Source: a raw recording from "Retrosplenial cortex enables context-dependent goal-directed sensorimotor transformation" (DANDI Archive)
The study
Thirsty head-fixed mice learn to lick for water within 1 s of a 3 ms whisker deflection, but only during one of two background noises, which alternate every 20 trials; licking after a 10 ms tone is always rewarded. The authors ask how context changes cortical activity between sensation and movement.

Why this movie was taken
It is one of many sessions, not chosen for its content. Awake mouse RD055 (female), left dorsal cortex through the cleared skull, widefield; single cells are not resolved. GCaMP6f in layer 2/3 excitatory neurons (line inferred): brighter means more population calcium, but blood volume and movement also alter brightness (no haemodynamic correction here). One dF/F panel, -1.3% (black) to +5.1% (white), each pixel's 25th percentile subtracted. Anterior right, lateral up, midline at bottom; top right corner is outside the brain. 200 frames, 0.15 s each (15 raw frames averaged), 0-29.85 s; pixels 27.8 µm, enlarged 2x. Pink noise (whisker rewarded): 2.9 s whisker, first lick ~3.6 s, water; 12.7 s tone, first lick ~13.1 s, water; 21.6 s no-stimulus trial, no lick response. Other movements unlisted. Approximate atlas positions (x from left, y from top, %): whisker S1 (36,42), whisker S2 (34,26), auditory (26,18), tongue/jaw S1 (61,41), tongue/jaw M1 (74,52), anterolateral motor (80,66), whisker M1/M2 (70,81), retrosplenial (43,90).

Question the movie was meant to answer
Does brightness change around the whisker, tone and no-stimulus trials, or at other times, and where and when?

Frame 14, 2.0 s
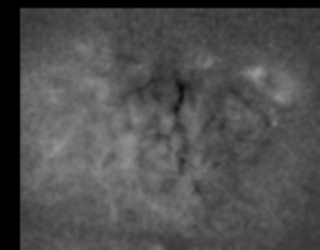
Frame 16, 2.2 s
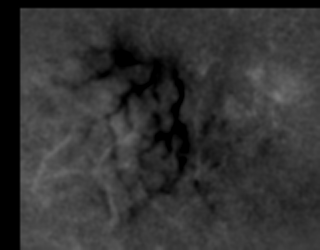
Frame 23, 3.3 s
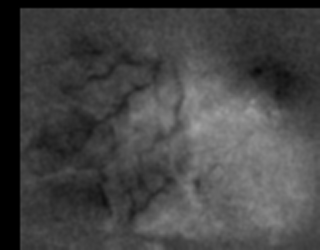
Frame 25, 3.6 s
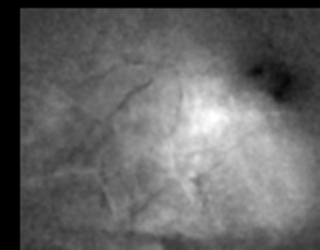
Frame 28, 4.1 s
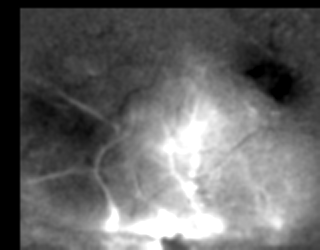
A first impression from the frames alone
A single segment switches sign: dark soon after bursts, bright later. Seen: the same short segment is dark at 2.0-2.2, 14.4, 19.2-20.4 and 26.4-26.7 s, soon after nearby activity, and bright and elongated at 10.2-10.9, 12.8 and 28.9-29.9 s, after dark pools have faded or are fading. It is among the first points to darken at 19.2 and 26.4 s. Inference: this may be a pial artery or the top of a penetrating arteriole that dilates early and then constricts below its resting width. The bright halo at 29.9 s leaves a small neuronal focus possible.

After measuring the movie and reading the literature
A small vessel-like spot darkens and brightens repeatedly
One small spot on a mouse's cortex turned repeatedly darker and brighter than its surroundings in both recordings of this mouse, probably because changing blood volume hides more or less of the fluorescence, but neither a fixed order after bursts of activity nor narrowing below the vessel's resting width was shown.

The claim kept is narrow: one fixed spot goes both darker and brighter than nearby tissue, in 2 of 2 sessions of one mouse. At the reader's dark times contrast falls to about -0.5 to -0.85% dF/F and at the bright times it rises to +0.5 to +0.97%. In 15 of 15 frames the centre stays within a pixel and the cross-section is symmetric, unlike the light-and-dark pair of a sideways shift. In the second session the spot sits at the same pixel.

The title's timing does not hold up. Darkening followed 8 of 10 local bursts here but 4 of 11 in the second session, 12 of 21 against 11.2 expected by chance. Large bursts show a trend, 5 of 5 and 4 of 6 (p 0.07 and 0.08). Later brightening is no commoner than chance. The 0.9 s lag of the main clip becomes 4.2 s in the other, and a response fitted on one session fails on the other. The spot also brightens near 22 s while local brightness is raised. Nor is it single: 10 interior sites pass the same test in this clip.

Changing blood absorption at a short vessel is still the best account, but it is inferred. The spot ends a branching network that darkens together at 2.0-2.2 s. In the one GFP movie, where calcium is not reported, vessel-like trees also go both ways. Elongated two-way sites occur in all four other mice, though these counts have no noise null. Vessel widening that darkens and narrowing that brightens GFP is known (PMC12119086).

Constriction below rest is not shown. F0 is the 5th percentile of the session and the clip subtracts a 25th percentile, so zero is not resting width. The second session has a bright plateau with dips; the main clip does not. A symmetric focus change was not tested, and a small neuronal part in the haloed last frame remains possible.

One episode deserves a look. In the second session, from 14.6 to 17.0 s, the spot is dark while the lateral trunk that seems to feed it is bright: 17 of 72 usable frames there, 0 of 29 in the main clip. Uneven timing along an arbour is known (PMC8270975). Diameters or a second wavelength would be needed.

Averaging and smoothing cannot reverse a spot's sign; percentile subtraction can decide which sign is shown, and a short excerpt can make the order look regular. The searched passages of the source paper do not mention the spot. I judge it a minor example of known blood masking.

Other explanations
1. Dilation then constriction below resting width: about 10%, within the vascular share. For: contrast climbs to +0.6 to +0.97 at 29-29.9 s. Against: no later brightening above chance (p 0.44, 0.60), no rebound, resting width unknown.
2. Small neuronal focus as sole cause: about 10%. For: halo at 29.9 s; the activity link is weak, so vascular coupling is not proven. Against: equally large dark swings of the same narrow shape; similar swings in GFP. An added neuronal part in the last frame is possible.
3. Image shift, focus or other optical cause: about 10%. Lateral shift is opposed by the symmetric profile in 15 of 15 frames. A symmetric focus change or tissue rise was not tested.
4. Percentile zero: does not cause the swings but decides which state is called bright; very likely matters.

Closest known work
Nearest, PMC12119086 (opened, passages): GFP in mouse cortex; vessel cross-section is inversely related to apparent GFP brightness, with dilation and contraction and sometimes vessel-shaped brightening. Same: two-way masking without calcium. Differs: mainly two-photon with vessel area measured.
PMC5003860 (opened, passages): uncorrected widefield GCaMP shows strong vessel artefacts; at 530 nm darker vessels mean dilation. Same mechanism; no single segment followed.
PMC8270975 (opened, passages): onset of dilation varies between vessel compartments in awake and anaesthetised mice. Same: uneven timing along an arbour. Differs: measured diameters.
PMC7481125 (opened, abstract and introduction): dilation spreads back to pial arteries. The order here was not constant.
PMC7556878 (not opened; abstract): arterial basal diameter follows neural activity up and down.
Left as new: only this one place in one mouse, and one episode of opposite sign between spot and trunk.

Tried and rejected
Lateral shift: rejected. Uniqueness: rejected. Consistent darkening after bursts: not supported over 21 bursts; a trend for large bursts only. Rebound brightening: not found. Activity kernel: fails across sessions. Time since burst: no consistent order. Bright = rest: favoured in one session of two. Spot and trunk independent: one episode only. Checks failed for software reasons and were rerun.
Processing: 15-frame averaging limits timing to 0.15 s and the 0.8 px smoothing widens the spot, but neither can make a fixed spot reverse sign over seconds. Percentile subtraction can set which sign is shown. A 30 s excerpt holding 10 bursts can make timing look regular by chance, which the second session suggests. Black clipping hides the deepest dark periods. Raw 100 frames/s data were not available.

